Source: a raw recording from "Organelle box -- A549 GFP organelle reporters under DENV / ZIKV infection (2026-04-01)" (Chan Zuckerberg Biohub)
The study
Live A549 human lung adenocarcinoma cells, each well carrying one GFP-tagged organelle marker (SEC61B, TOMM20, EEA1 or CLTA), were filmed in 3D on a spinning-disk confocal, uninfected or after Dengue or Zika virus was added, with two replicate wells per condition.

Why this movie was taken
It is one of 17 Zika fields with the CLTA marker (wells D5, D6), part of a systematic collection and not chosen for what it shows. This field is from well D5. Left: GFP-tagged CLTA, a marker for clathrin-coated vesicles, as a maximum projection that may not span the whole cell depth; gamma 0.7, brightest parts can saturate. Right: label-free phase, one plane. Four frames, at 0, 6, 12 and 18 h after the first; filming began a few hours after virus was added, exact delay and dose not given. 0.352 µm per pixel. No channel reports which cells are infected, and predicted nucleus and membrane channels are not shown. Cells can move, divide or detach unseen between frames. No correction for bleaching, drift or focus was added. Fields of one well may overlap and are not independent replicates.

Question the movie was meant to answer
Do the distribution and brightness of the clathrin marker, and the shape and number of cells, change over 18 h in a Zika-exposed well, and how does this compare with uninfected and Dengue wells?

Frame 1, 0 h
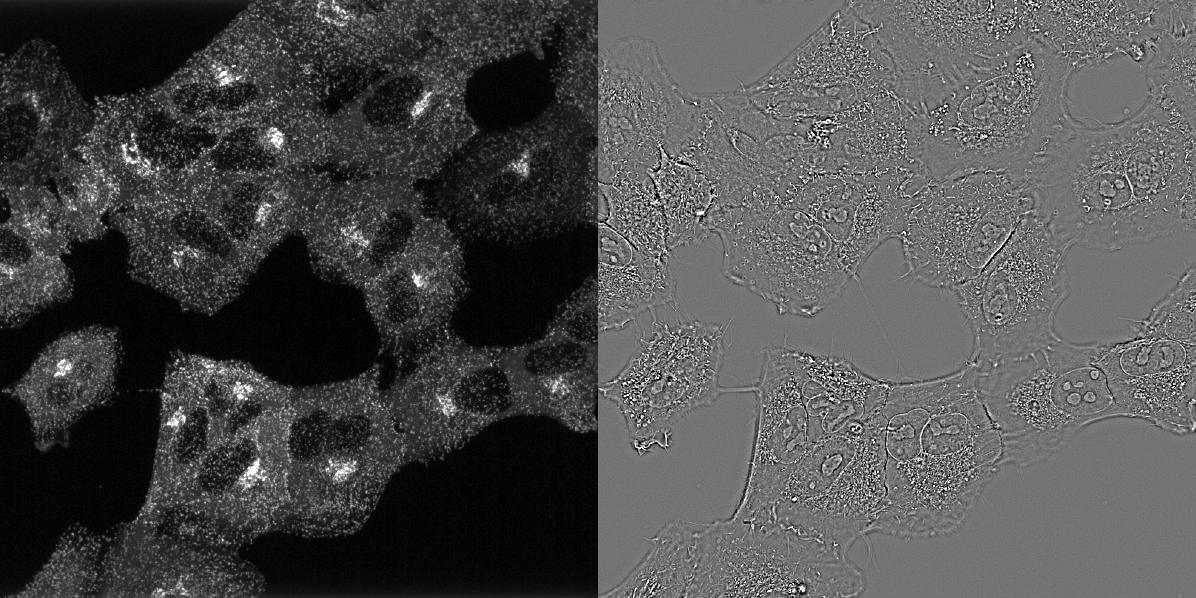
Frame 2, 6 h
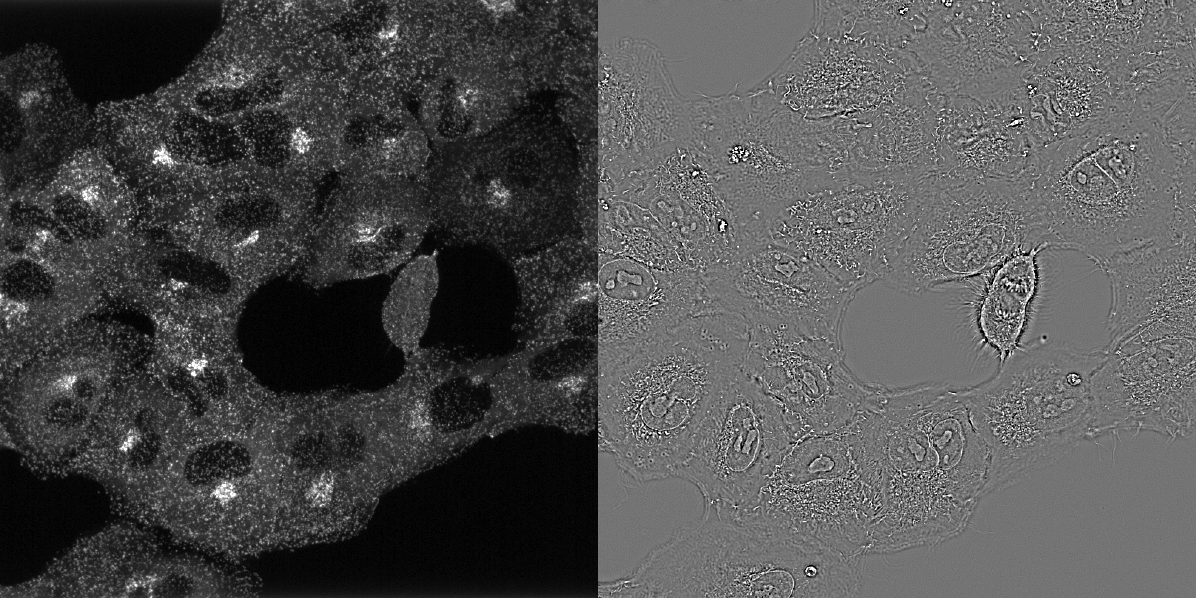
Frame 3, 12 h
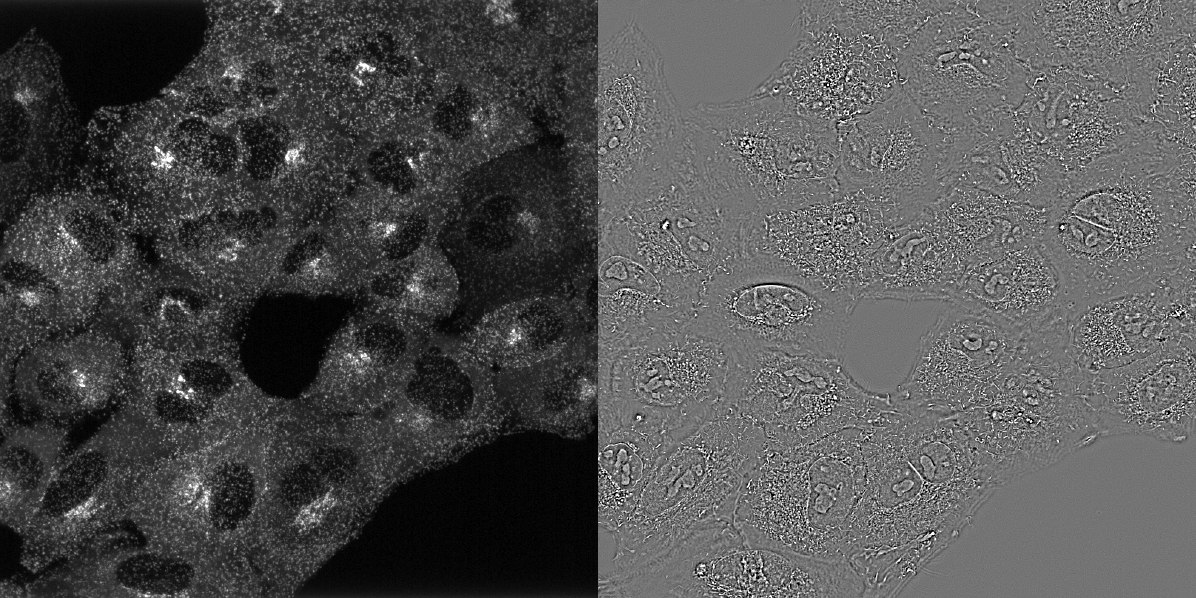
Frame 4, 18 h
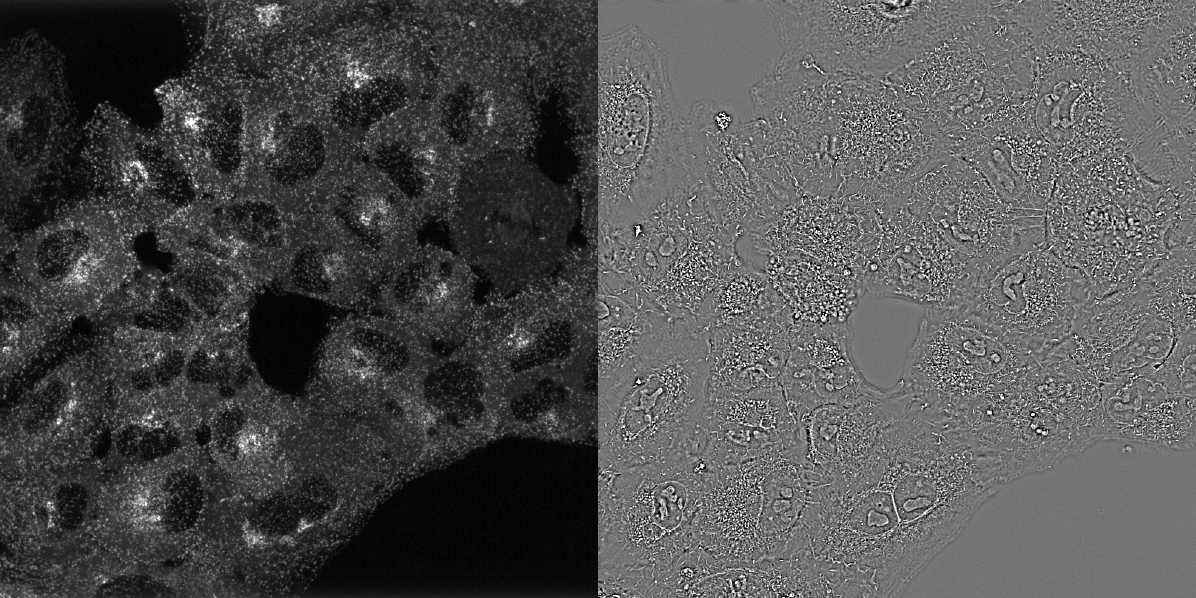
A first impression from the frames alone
A cell with two apposed nuclei appears to enter one mitosis with a single long plate and clathrin-rich flanks. The frames show two nuclei pressed along a straight border at 0, 6 and 12 h. At 18 h there is one CLTA-excluding plate nearly 20 µm long, with brighter CLTA on both sides and no nuclei. Clathrin on mitotic spindles is established. The inference is that a binucleate cell pooled two chromosome sets on one spindle, a route to polyploidy. The low expression probably makes the spindle pool easier to see. An uninfected well shows similar plates and flanks, so only the binucleate origin is unusual, not the spindle clathrin.

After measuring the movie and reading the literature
A two-nucleus cell appears to form one plate
In a Zika-exposed well, one lung cancer cell (of two two-nucleus cells followed in the field) shows two pressed-together nuclei at three time points and, at the fourth, no nuclei and a single long plate between two clathrin-rich zones, most likely a known kind of division that no DNA label was there to confirm.

What decides this case is missing: no DNA, tubulin or membrane label is shown, and the movie ends at the plate. Shared chromosomes, clustered centrosomes and polyploid daughters are therefore untested.

What is seen is one cell. At 0, 6 and 12 h this dim A549 cell shows two nuclei, each with nucleoli, flattened against each other. They share one clathrin-marked Golgi cluster, and no CLTA boundary peak lies between them at 2 of 3 frames; a bump at 0 h is ambiguous. In an uninfected pair with two Golgi clusters a CLTA line is visible by eye, so a boundary can show, though I did not measure that profile. Dimness helps follow the cell but is not unique to it.

At 18 h no nuclei or Golgi cluster are seen. A rounded cell holds one CLTA-poor plate between two brighter lobes, with phase granules along it. The plate is 0.47 of the flank level, and deeper than 1,781 random lines (0.586 against a minimum of 0.679), a descriptive test because the plate line was fitted. Its length is about 18 µm in 5 of 6 settings and 9.9 µm in one. The only measurable uninfected control gives 10.6 µm in 1 of 3 settings and fails in two; a second control gives none. That it is longer than normal is provisional.

The best reading, about 75%, is that both nuclei entered mitosis and their chromosomes shared one bipolar spindle. A cleft nucleus, sister cells confused across a 6 h gap, or two plates in projection remain possible. Maximum projection could hide a pole or a cell boundary but would tend to fill, not create, a dark line.

Two parts of the first reading fail. Low expression does not raise spindle contrast: 1.53 here, 1.74 in a brighter control. And a binucleate cell is not unusual here: a second in this field stays in interphase throughout and a Dengue field has others. So 1 of 2 binucleates followed made the transition, and 0 of 5 other movies showed it. Nothing ties it to Zika.

The biology is known. Binucleate human cancer cells, including lung H1299, mostly enter mitosis, bipolar or multipolar (PMC3208627), and binucleate bronchial cells divide in a bipolar way (PMC5355243). CLTA-GFP marks spindles (PMC2994903). Doubling the genome widens plates by 19-29% (PMC13661270), less than the apparent gain here, which counts against a simple doubling or against my length measurement. Zika and dengue can give multipolar spindles in HeLa (PMC5303270); this one looks bipolar. What is left is a single label-free A549 example, in a record that mentions no drug and has no paper.

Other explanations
(1) One deeply cleft or lobed nucleus: about 10%. For: very tight border. Against: separate outlines and nucleoli at 0-6 h, two dark areas in GFP at 6 h.

(2) Two dim sister cells, one lost or divided unseen while the other reached metaphase: about 8%. For: 6 h gaps, CLTA bump at 0 h. Against: one Golgi cluster, no boundary peak at 6 and 12 h, same large territory at 18 h.

(3) Two plates end to end, or a multipolar figure in projection: about 5%. For: plate deepest at -7.5, -4 and +8 µm with a shallower middle; upper lobe offset. Against: one central clathrin lobe per side.

(4) Fold or nucleus seen edge-on: about 2%. Against: nuclei and Golgi cluster lost, enriched flanks, aligned phase granules.

PROJECTION AND PROCESSING: a maximum projection can fill in a plate, hide a tilted or extra pole and blur a boundary between overlapping cells; phase is one plane. It is unlikely to create a dark line, since bright signal above or below would erase it. Intensities were recovered by inverting gamma 0.7 from resized frames with clipping, so ratios are approximate. Strip averaging sharpens a straight line and sets the measured length, as the settings show. Four frames omit nuclear breakdown and the outcome.

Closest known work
Nearest: PMC3208627 (opened at passages). Binucleated HCT116, H1299 (lung) and HeLa cells made with cytochalasin B were filmed; 86-91% entered mitosis; bipolar and multipolar mitoses of tetraploid cells and centrosome clustering are shown. Same event; differs in drug induction, DNA label and cell line. Left as new: only one label-free A549 example, with no drug mentioned in the record.

PMC5355243 (opened at passages): bipolar divisions of binucleated bronchial epithelial and mesothelial cells; binucleation in untreated cells 0.92% and 7.19%. Differs in asbestos, FISH and number of cells.

PMC11287020 (opened at passages): lines differ in bipolar or multipolar mitosis after cytokinesis failure; the search term A549 returned no passage about A549.

PMC13661270 (opened at passages): plate width grows 19% in tetraploid and 29% in hypooctaploid RPE1-derived cells. Same direction; the apparent gain here is larger and poorly controlled.

PMC2994903 (opened at passages): CLTA-GFP on the spindle in U2OS. PMC2518958 (not opened; title and abstract): clathrin on the spindle.

PMC5303270 (opened at passages): Zika and dengue infection give extra centriolar foci and multipolar spindles in HeLa. Differs: this figure looks bipolar and infection of the cell is unknown.

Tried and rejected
Automatic plate fit on uninfected1_8 frame 1 failed (0-0.4 µm), so it gives no length although the figure is visible. Candidate second mitosis in main frame 4 near (353,457): only dim overlapping cytoplasm. Long dark bar in ZIKV2_3 frames 3-4: present at both, read as an elongated nucleus. Paired nuclei in uninfected1_8 frames 3-4: two Golgi clusters and a CLTA line between them, probably separate cells; this positive control for the border test was judged by eye, its profile was not measured. Bright GFP spots around the 18 h plate: not symmetric, not claimed as poles. No A549-specific paper found in two searches.

